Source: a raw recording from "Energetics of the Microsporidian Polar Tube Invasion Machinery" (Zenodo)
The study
The authors film live spores of the microsporidian Anncaliia algerae in a polar tube firing (germination) assay, in media containing 0, 0.5, 1, 2, 3 or 4% methylcellulose. Methylcellulose thickens the medium and raises its viscosity; 0% is the control.

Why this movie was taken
It is one of many single-spore recordings collected across the methylcellulose series; this one is at 0.5%. One greyscale channel of high-speed transmitted light (exact contrast method uncertain); there is no fluorescent marker, and brightness reflects refraction and focus. Single panel, 38.6 by 42.2 µm, 0.1524 µm per pixel; 179 frames, 7.59 ms apart (about 132 per second), 0 to 1.35 s. Time 0 is only the clip start; the germination trigger, its timing and the temperature are unknown. The authors cropped the clip in space and time around one spore, so earlier and later events and anything outside the crop are missing; other spores and their tubes may be in view. Out-of-focus parts may be faint or invisible. Light smoothing and a fixed nonlinear contrast curve that boosts faint detail were applied.

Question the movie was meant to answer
How does the polar tube of a spore behave over time in medium of this viscosity?

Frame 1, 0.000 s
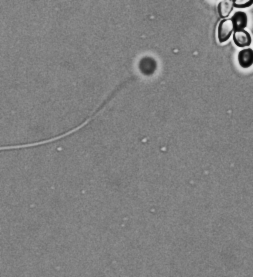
The system is a group of *Anncaliia algerae* spores, microsporidian parasites that infect by firing a polar tube. From other work, the dormant spore has a stiff chitin and protein wall enclosing the tube as a coil around the sporoplasm, the infectious cell contents, with a posterior vacuole behind. On germination, internal pressure, thought to rise through water influx, breaks the anterior wall. The tube then shoots out in roughly a second or less, probably turning inside out as it lengthens at its tip, and the sporoplasm is driven through it. Methylcellulose raises drag on the emerging tube, so this clip tests how firing copes with a mildly thickened medium.

Here the clustered spores, about 3 to 4 µm long, show no tube outside their walls, so none has visibly fired yet. Their differing refractility may reflect tilt, focus or internal state, and cannot alone show which will germinate. Another spore, outside the crop, has apparently already fired: its tube enters as a smooth curve and fades toward a round body about 3 µm across. That body is probably a sporoplasm delivered at the tube tip, although an out-of-focus spore seen end-on is also possible.

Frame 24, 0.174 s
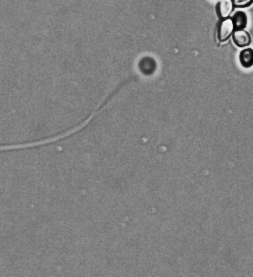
A spore in the cluster has probably just begun to fire. Between 0.144 and 0.174 s a small dark knob appears about half a micrometre beyond the pointed end of the left-hand spore, first detectable at about 0.16 s. The likeliest reading is the first stretch of polar tube, with the knob as its growing tip, driven out by internal pressure after the wall opens. The knob sits directly on the pointed end, so this spore is the likely source. A faint dark line along its flank is no evidence for a tube from a neighbour: it follows the spore's outline, including the lower side, before the knob appears, as an out-of-focus fringe would. So short a projection gives no reliable speed yet.

Focus also drifts through the interval, so the spores' brighter interiors and the broader look of the older tube cannot be read as swelling or discharge. The knob's abrupt appearance is harder to explain that way. The older tube and the round body stay in place, consistent with a completed firing, though they do not settle the body's identity.

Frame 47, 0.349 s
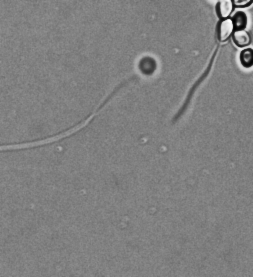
The spore is now clearly firing: its polar tube has grown from a stub of less than 1 µm to about 14 µm, which confirms that the earlier knob was a tube tip. Extension accelerates. The tip creeps at roughly 20-45 µm/s until about 0.26 s, then reaches about 165 µm/s over the last 30 ms. Drag should rise as more tube is exposed, so this spurt suggests that driving pressure overcame an early resistance, perhaps at the exit. Early growth tilted out of focus could exaggerate the change.

The tube bends about 4-5 µm from its base, and that bend stays nearly in place while the tip moves on. This favours new tube being added at the tip by eversion over the whole tube sliding forward.

The tube's visible base stays at the left-hand spore's pointed end, which supports that spore as the source. No spore visibly collapses and no sporoplasm has emerged from the new tube.

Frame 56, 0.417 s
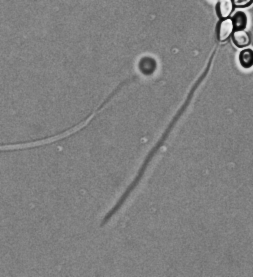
The polar tube is in its fast phase. It lengthens from about 14 to 33 µm in 68 ms, and its tip accelerates from roughly 165 to 350-400 µm/s. The spore still has enough driving pressure to speed up in the thickened medium, with no sign of stalling.

Eversion gains support: the bend near the base and new bends farther along persist as the tip moves on. A small particle beside the tube also stays in place while more than 10 µm of tube extends past it, whereas a sliding shaft should drag it along, unless it is stuck to the glass or lies at another depth.

This qualifies my earlier remark that drag rises with exposed length. With eversion the outer wall is stationary, so the medium mainly resists at the tip, and friction inside the tube probably matters more.

The left-hand spore shows no clear collapse and no cargo has emerged, but a stiff wall need not collapse as contents leave. Other work puts the start of sporoplasm transport at about half extension (PMC10381864), so some cargo may already be entering the tube unseen.

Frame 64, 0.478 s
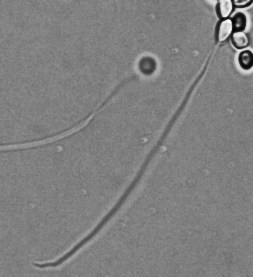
The polar tube has passed its fastest phase but is still firing. It grows from about 33 to 45 µm, its tip holding roughly 300 µm/s until 0.447 s, then falling abruptly to about 80-150 µm/s as it turns sharply sideways. A steady loss of pressure or rising internal friction alone would probably slow it more gradually, so a local cause is likely, such as the tip meeting the glass or another obstacle, or uneven eversion at its rim. A turn out of the focal plane could also shorten the apparent advance.

The earlier tip position still lies almost on the tube's path while new length and bends form beyond it, again favouring eversion at the tip.

The left-hand spore keeps its refractile body, with no clear collapse, and no sporoplasm has emerged. Neighbouring spores shift about 0.2 µm while nearby particles stay put, perhaps because the firing spore moves slightly and pulls on its contacts.

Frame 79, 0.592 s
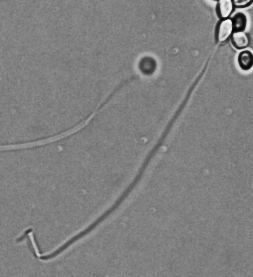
The polar tube is still lengthening, but slowly, and its distal end is now folding rather than driving ahead. Visible length rises from about 45 to roughly 51 µm. The tip falls from about 100 to 45 µm/s by 0.516 s, then stops advancing after 0.554 s and swings back. Its last few micrometres change from a wave to an arc with an isolated dot, then to a sharp zigzag. Those abrupt contrast changes and gaps suggest loops leaving the focal plane, so length and speed are minimum estimates.

The likeliest process is buckling as continued eversion pushes against a hindered tip; weakening pressure or curved growth could contribute. The notion of a stationary outer wall needs qualifying: the large distal bend has shifted about 2.5-3 µm, so this part moves and flexes, and bend position here no longer separates eversion from sliding.

The dot does not persist and is probably tube seen end-on, not cargo. No sporoplasm has emerged, and the left-hand spore shows no collapse.

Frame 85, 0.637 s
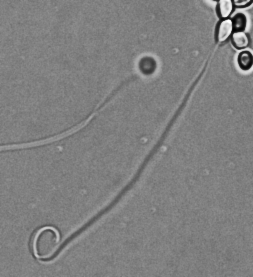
The firing tube has nearly stopped lengthening, and its distal end now swings from a zigzag into an open hook. Between 0.592 and 0.622 s the last few micrometres turn over, so that the tip, which had pointed away from the shaft, curls back toward it. The hook, about 3.5 µm across, then barely changes. Visible length is now roughly 52-53 µm, but the small gain could just be tube rotating into focus.

The hook corrects my reading of the zigzag as folding: it was more likely a smooth three-dimensional curl seen nearly edge-on, which weakens the case for buckling at a hindered tip. A likely cause is release of bending or twist as extension ends, perhaps with curvature left from coiling inside the spore. Residual flow or tip contact with the glass could also turn it.

Slowing this complete suggests that most available tube is out. No sporoplasm bulges at the tip and the left-hand spore still looks full, so cargo delivery may still lie ahead.

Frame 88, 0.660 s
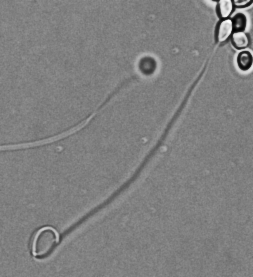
The polar tube is no longer measurably lengthening. Its shaft is relaxing sideways while the tip stays almost where it was. The shaft just before the hook shifts about 0.7-1 µm toward the tip over 23 ms, so the open hook closes into a narrower loop in projection, and no extra tube appears beyond the tip. A free end being pushed by eversion should keep moving, so the main activity here is probably elastic relaxation or slow residual flow rather than extension.

The hook and shaft differ in contrast, with a sharp change at the loop's far bend, so they probably lie at different depths, and the apparent closure is more likely overlap than contact. The same tilt could explain a slight loss of visible length.

In other *A. algerae* firings, extension is followed by a pause before the sporoplasm emerges. This stage fits such a pause, but the left-hand spore still looks full and nothing swells at the tip.

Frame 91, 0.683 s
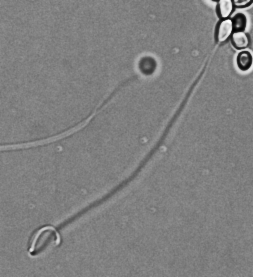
The polar tube is still relaxing rather than growing. The shaft before the hook sweeps about another 1 µm sideways in 23 ms and now passes across the tip, which projects on its far side. Neither part is visibly deflected as they cross, which strengthens the reading that they lie at different depths and are overlapping, not touching.

The last 2-3 µm, from the hook's crest to the tip, moves only about 0.2-0.3 µm, while the loop's far bend shifts roughly 0.7 µm with the shaft. The end is therefore probably held, perhaps against the glass, while the more flexible or freer shaft swings. Stored bending or twist could drive this, and residual internal flow could contribute. Motion toward or away from the focal plane may also hide movement at the tip.

Nothing lengthens or swells beyond the tip, so sporoplasm delivery is still not visible. The left-hand spore keeps its outline, but a faint grey patch is just emerging in its refractile interior, a possible early sign that its contents are rearranging.

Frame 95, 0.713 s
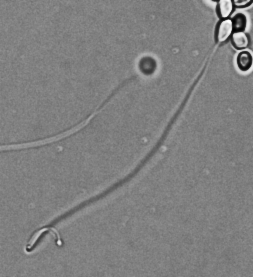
The polar tube is still relaxing around a nearly fixed end, but more slowly. Over 30 ms the shaft before the hook sweeps roughly another 0.8-0.9 µm in the same direction, or about 30 µm/s against some 40 µm/s before. Slowing without overshoot is what a bent, springy tube damped by the thickened medium would do, though fading internal flow could look similar.

The shaft has swung clear of the tip and now crosses the hook's crest, so in projection the loop has nearly collapsed into a hairpin. Its far bend shifts about 0.7 µm, while crest and tip move only about 0.2 µm, supporting an end that is held while the shaft swings.

A compact refractile dot, about 0.6-0.7 µm across, appears at the tip by 0.698 s and persists. It could be the first material emerging, but is more likely the tip tilting toward end-on; sustained enlargement would separate these. The left-hand spore lies still, yet the grey patch inside it is a little darker, while neighbouring interiors show no such change. Contents may be shifting or leaving inside the rigid wall, although a slight tilt could contribute.

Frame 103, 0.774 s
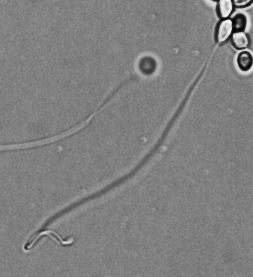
The polar tube's end has come to life again: the refractile dot opens into a short, upturned rod just over 1 µm long, and the outermost point moves about 1.5-2 µm. Most of this happens between 0.736 and 0.751 s, at roughly 70-80 µm/s, and then it nearly stops. Because the dot lengthens into a tube-like segment instead of swelling into a ball, it was probably tube seen end-on that has since tilted into the focal plane. Renewed eversion at the tip could also have added to it.

This weakens my reading of a held tip: any contact was temporary, and it may have let go here, since the bend at the rod's base has also shifted about 0.8 µm outward.

The shaft keeps drifting the same way but only about 0.5 µm in 61 ms, so its relaxation is dying away, as expected for a damped elastic tube. No rounded sporoplasm has emerged, but the grey patch in the motionless left-hand spore keeps darkening, consistent with contents being replaced inside the spore before anything shows at the tip.

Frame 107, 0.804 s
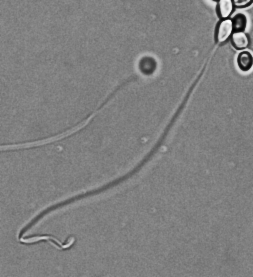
The polar tube's distal end has sprung into a more open shape, probably releasing stored bend or twist rather than extending. The loop's far bend moves about 1.6 µm in 30 ms, but roughly 1.1 µm of that comes in a single 7.6 ms step ending at 0.796 s (about 140 µm/s). The overlapped shaft and hook thereby separate into a clear V. The arm from bend to crest stays near 4 µm, and the outermost point hardly moves, so this is reorientation without measurable growth.

The shaft's end nearest the bend also sweeps about 1 µm further in its earlier direction, correcting my reading that its relaxation was dying away. Creep followed by a jump suggests that something restrained the bend and then let go, perhaps contact with the glass or between the two arms. Loss of the dark spot at the bend fits a steep segment tilting. A pulse of internal flow could also straighten the tube. No sporoplasm swells at the tip, and the left-hand spore's grey patch darkens only gradually, with no sudden discharge to match the jump.

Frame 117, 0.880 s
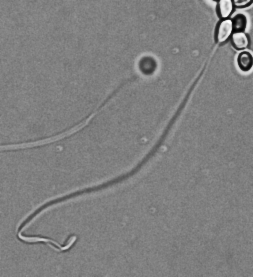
The polar tube is settling after its jump, with little or no further extension and no visible cargo at the tip. The shaft nearest the end sweeps another 0.7-0.8 µm away from the hook, opening the V wider. Most of this happens by about 0.842 s, at roughly 20 µm/s, and little follows. Fast release then slowing without rebound is what a bent elastic tube damped by the medium would do, although fading internal flow remains possible.

The far bend moves about 0.6-0.7 µm and changes from a sharp corner to a rounder elbow. The terminal rod lengthens by about 0.5 µm in projection, which could be more tube tilting into focus or a trickle of new tube everting. The rounding argues against a permanent kink at the bend, which might have hindered cargo passage.

The firing fits the static phase described between extension and sporoplasm emergence, when cargo is thought to be moving inside the tube (PMC10381864). In keeping with that, the grey patch in the motionless left-hand spore grows darker while its neighbours do not. An expanding posterior vacuole, seen pressing out the contents in another microsporidian (PMC10865828), could produce it, but nothing here identifies the patch.

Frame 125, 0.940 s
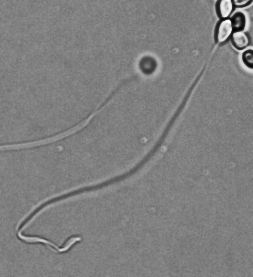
The fired polar tube is nearly settled, and the notable new motion is among its neighbours. The lowest spore of the cluster holds still until about 0.903 s, then moves roughly 0.8-0.9 µm away by 0.940 s, at about 25 µm/s, and its refractile interior changes shape, as if it is turning. As it leaves, the two spores between it and the firing spore also shift by about 0.15-0.25 µm, while nearby particles and the left-hand spore stay put, so bulk flow or stage movement is unlikely. Release of a strained contact explains this shared step best. Recoil from the lowest spore's own firing is possible, but its far side leaves the crop and no new tube is visible.

On the fired tube, the terminal rod gains about 0.8 µm in projection and develops a slight bend, while the segments behind it keep their lengths and the shaft barely moves. Slow residual eversion at the tip would do this; more tube tilting into focus would look alike. No bulge travels along the shaft or forms at the tip, but the grey patch in the left-hand spore goes on darkening, so contents may be moving out of sight inside spore and tube.

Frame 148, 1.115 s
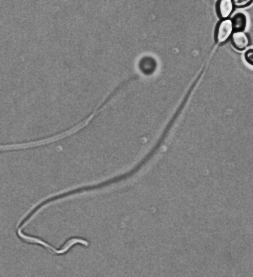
The polar tube is probably still everting slowly at its tip. The segment beyond the crest gains roughly 1.2-1.8 µm in projection and arches over. It gains only about 0.4 µm by 1.031 s, then most of the rest by 1.085 s at about 15 µm/s. The segments already visible keep their lengths and stay nearly in place while new length appears beyond them, as tip eversion predicts. Visible length is now around 56 µm, some 4 µm past the plateau reached when fast growth ended, so my statement that growth had ended was premature. A curved end still tilting into focus could nevertheless produce part of the gain.

The shaft and far bend barely move, so elastic relaxation there is largely finished. The lowest spore drifts about another 0.5 µm, far more slowly than before, and the dark neighbour shifts slightly, suggesting that the cluster's contacts are resettling. No tube is seen from either.

No rounded cargo appears at the tip. Inside the left-hand spore the grey patch is now plain, although the spore has not moved. Its contents are therefore probably being displaced during this quiet phase, and residual pressure may be feeding a little tube extension at the same time.

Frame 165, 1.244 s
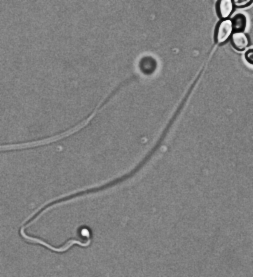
The polar tube has probably begun delivering the sporoplasm. From about 1.183 s the tip carries a knob roughly 0.6 µm wide. Between 1.221 and 1.244 s this gives way to a bright, rounded body on an upturned end, with a core about 1.3 µm across, or a little over 2 µm with its dark rim. It is clearly wider than the tube and the earlier dot, so tube seen end-on is now unlikely. Infectious cargo squeezed through the narrow tube would round up like this on release.

The far bend also shifts about 0.5-0.6 µm toward the tip and the distal bends soften, while visible tube length slips from about 56 to 55 µm, so the tube may already be starting to shorten. A pulse of internal flow could also move the bends. Emergence comes roughly 0.6 s after the main extension ended, supporting a near-static phase before delivery.

The left-hand spore has given advance notice: its grey interior patch darkened steadily through that phase and still lies in a spore of unchanged outline. From other work, the expanding posterior vacuole presses contents out and remains inside the rigid coat (PMC10865828), which would fit. This delivery makes a sporoplasm the likelier reading of the older round body.

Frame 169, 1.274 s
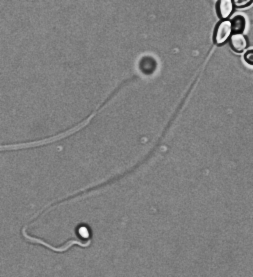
The polar tube is delivering more sporoplasm, strengthening the reading that the body at its tip is emerging cargo. The body widens by about 0.4 µm with its rim, while its bright core lengthens from about 1.3 to 1.8 µm. If it is roughly globular, its volume grows by more than half in 30 ms. The tapered link to the tube is replaced by a smoother oval, as expected if a membrane-bound cell inflates and rounds up outside.

The long shaft fades to well under half its former contrast. Loss is clear first in the half nearer the spore and later toward the far bend, as if the rear of the cargo were passing along the tube and leaving thinner contents behind. Tubes in other firings of this series, including one without methylcellulose, also fade as cargo emerges, although a shift in depth adds to it here. Visible length falls by another micrometre, so the tube is shortening.

The left-hand spore's grey patch, already present during the quiet phase, now spreads toward the tube exit. This spore moves about 0.3 µm, so tilt could contribute. The shift itself may be the first tug of a tube coming under tension.

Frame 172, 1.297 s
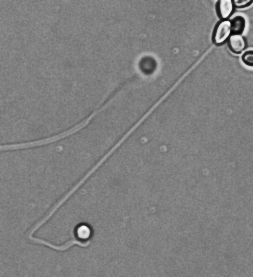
The fired polar tube has abruptly pulled taut while the sporoplasm rounds up. Within about 15 ms, the long curved shaft snaps into a nearly straight line, its middle moving roughly 4 µm sideways. The shaft's projected length falls from about 42 to 40 µm, the whole visible tube's from about 53.5 to 49.5 µm, and the far bend sharpens and moves about 1 µm toward the body. The shortening favours elastic recoil under tension over a pressure pulse, though changing tilt could contribute. In other *A. algerae* firings the tube also shortens rapidly once the sporoplasm is released (PMC10468886), probably because its wall relaxes as the cargo leaves.

The spores shift about 0.1-0.25 µm toward the tube, as if tugged, while the sporoplasm stays in place, so its attachment or drag may anchor that end. It is now nearly circular, about 3 µm across and still enlarging, similar to the older round body.

The shaft returns thin, bright and evenly focused, so part of its earlier fading came from movement in depth. Its contrast nevertheless stays lower than before delivery, which also fits a tube that has lost dense contents. The left-hand spore's grey patch persists, consistent with partial emptying.

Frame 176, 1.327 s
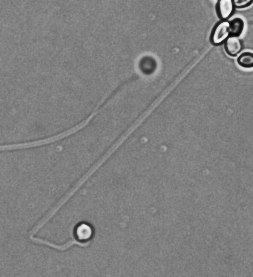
The fired polar tube is still under tension, but the abrupt snap has given way to a slow tug on its spore. Over 30 ms the left-hand spore moves about 0.3 µm toward the tube and its lower neighbours about 0.7 µm, while the upper spore stays put. The attached group therefore seems to pivot around its contact with the upper spore as the tube recoils, slowed by drag from the medium. The straight span to the far bend shortens by only about 0.3-0.4 µm, and the sporoplasm stays in place, still a good anchor.

The shaft grows broader and fainter while nearby particles hold their appearance better. Lift or sag out of focus is likelier than true swelling, although wall relaxation cannot be excluded.

The sporoplasm is not finished growing: it widens from about 3.0 to 3.2 µm and its centre darkens. Late inflow of cargo or water uptake by the released cell could do this, with a small change of focus contributing. Growth is slower than during emergence, so bulk delivery is probably nearly complete. The left-hand spore's grey patch enlarges, consistent with lost contents, although its tilt is also changing.

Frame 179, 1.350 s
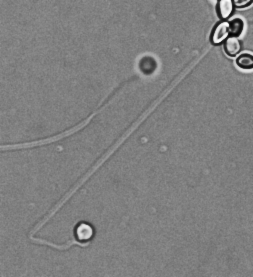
The fired polar tube is settling toward mechanical balance, with its tension nearly spent. The lower neighbours still swing toward the tube, but only by about 0.15-0.25 µm in 23 ms, less than half their earlier pace, and the left-hand spore moves about 0.1 µm or less. The straight span and far bend barely change, and the slight flattening of the bends next to the sporoplasm is probably residual relaxation. Slowing without rebound fits elastic recoil damped by the medium.

The sporoplasm stays round but still widens a little, to about 3.4 µm, and the left-hand spore keeps its grey patch. Bulk delivery looks nearly complete; the last growth may be late inflow, water uptake or a slight loss of focus. The cell remains beside the tube end, with no visible detachment.

In 0.5% methylcellulose, this spore therefore extended about 56 µm of visible tube, peaked near 350-400 µm/s and delivered cargo roughly 0.6 s after fast extension ended. Other work gives speeds up to 300 µm/s for *A. algerae* tubes (PMC10468886), so firing here was not obviously slowed. One spore cannot show what the added viscosity changed.

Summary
An *A. algerae* spore fires a hollow polar tube and sends its infectious sporoplasm through it, probably driven by internal pressure. The left-hand spore's tube first showed at its pointed end as a stub by 0.174 s. It crept out until about 0.26 s, then accelerated to 350-400 µm/s by 0.417 s. It slowed abruptly after 0.447 s and reached about 52 µm by 0.622 s. Early bends stayed put as new tube appeared beyond them, which supports eversion at the tip.

From 0.64 to 1.1 s the shaft and distal hook reshaped in sweeps and jumps, probably as stored bend or twist was released, and the terminal segment lengthened slowly, bringing visible length to about 56 µm. During the same quiet phase a grey patch darkened steadily inside the motionless spore. A knob at the tip from 1.183 s became a rounded body by 1.244 s, most likely the emerging sporoplasm. It reached about 3 µm by 1.297 s and 3.4 µm by 1.350 s. As it emerged the shaft faded, shortened and snapped straight. The tube then tugged the attached spores toward it, and motion was fading at the end.

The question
This movie answers the question clearly for the sequence of one firing, but only partly for speed and length. In 0.5% methylcellulose the tube started slowly, extended rapidly (0.349-0.447 s), slowed and curled (0.478-0.622 s), stayed nearly static for about 0.6 s with slow growth at its tip, delivered apparent cargo (from 1.221 s) and pulled taut (1.274-1.297 s). The mild thickening did not prevent full firing or delivery. One firing without methylcellulose from the same series runs through extension, a quiet phase of similar length and delivery in the same order. Lengths are projected minima, because parts of the tube left the focal plane, and the germination trigger was not seen. The effect of viscosity is not answered: that needs many spores compared across concentrations, including 0%.

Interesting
1. The visible tube shortened from about 56 to 48-49 µm as cargo emerged. About 4 µm of this came with the straightening near 1.28 s, and the spores then pivoted toward the tube. The wall may relax elastically as cargo leaves; rapid shortening after release is known in this species (PMC10468886). I am fairly confident of tension, less so of how much is tilt. Three-dimensional imaging with a tube-wall label would separate them.

2. The shaft lost contrast as cargo emerged, apparently first near the spore and then toward the far bend. This could be the rear of the cargo passing and the tube emptying. It is moderately likely, because other firings of this series also fade at delivery, but this shaft also moved in depth. Labelled cytoplasm, tracked through bent and straight tubes, would show whether an emptying front passes and whether bends delay it.

3. The grey patch in the firing spore darkened from about 0.6 s, long before cargo appeared outside, while neighbouring spores showed nothing similar. It then spread as delivery began. An expanding posterior vacuole, which presses out contents in another microsporidian (PMC10865828), could replace the departing contents during the quiet phase. I am confident of the change before 1.24 s, because the spore was then still, but not of its identity. Imaging labelled cytoplasm and vacuole membrane together would show it.

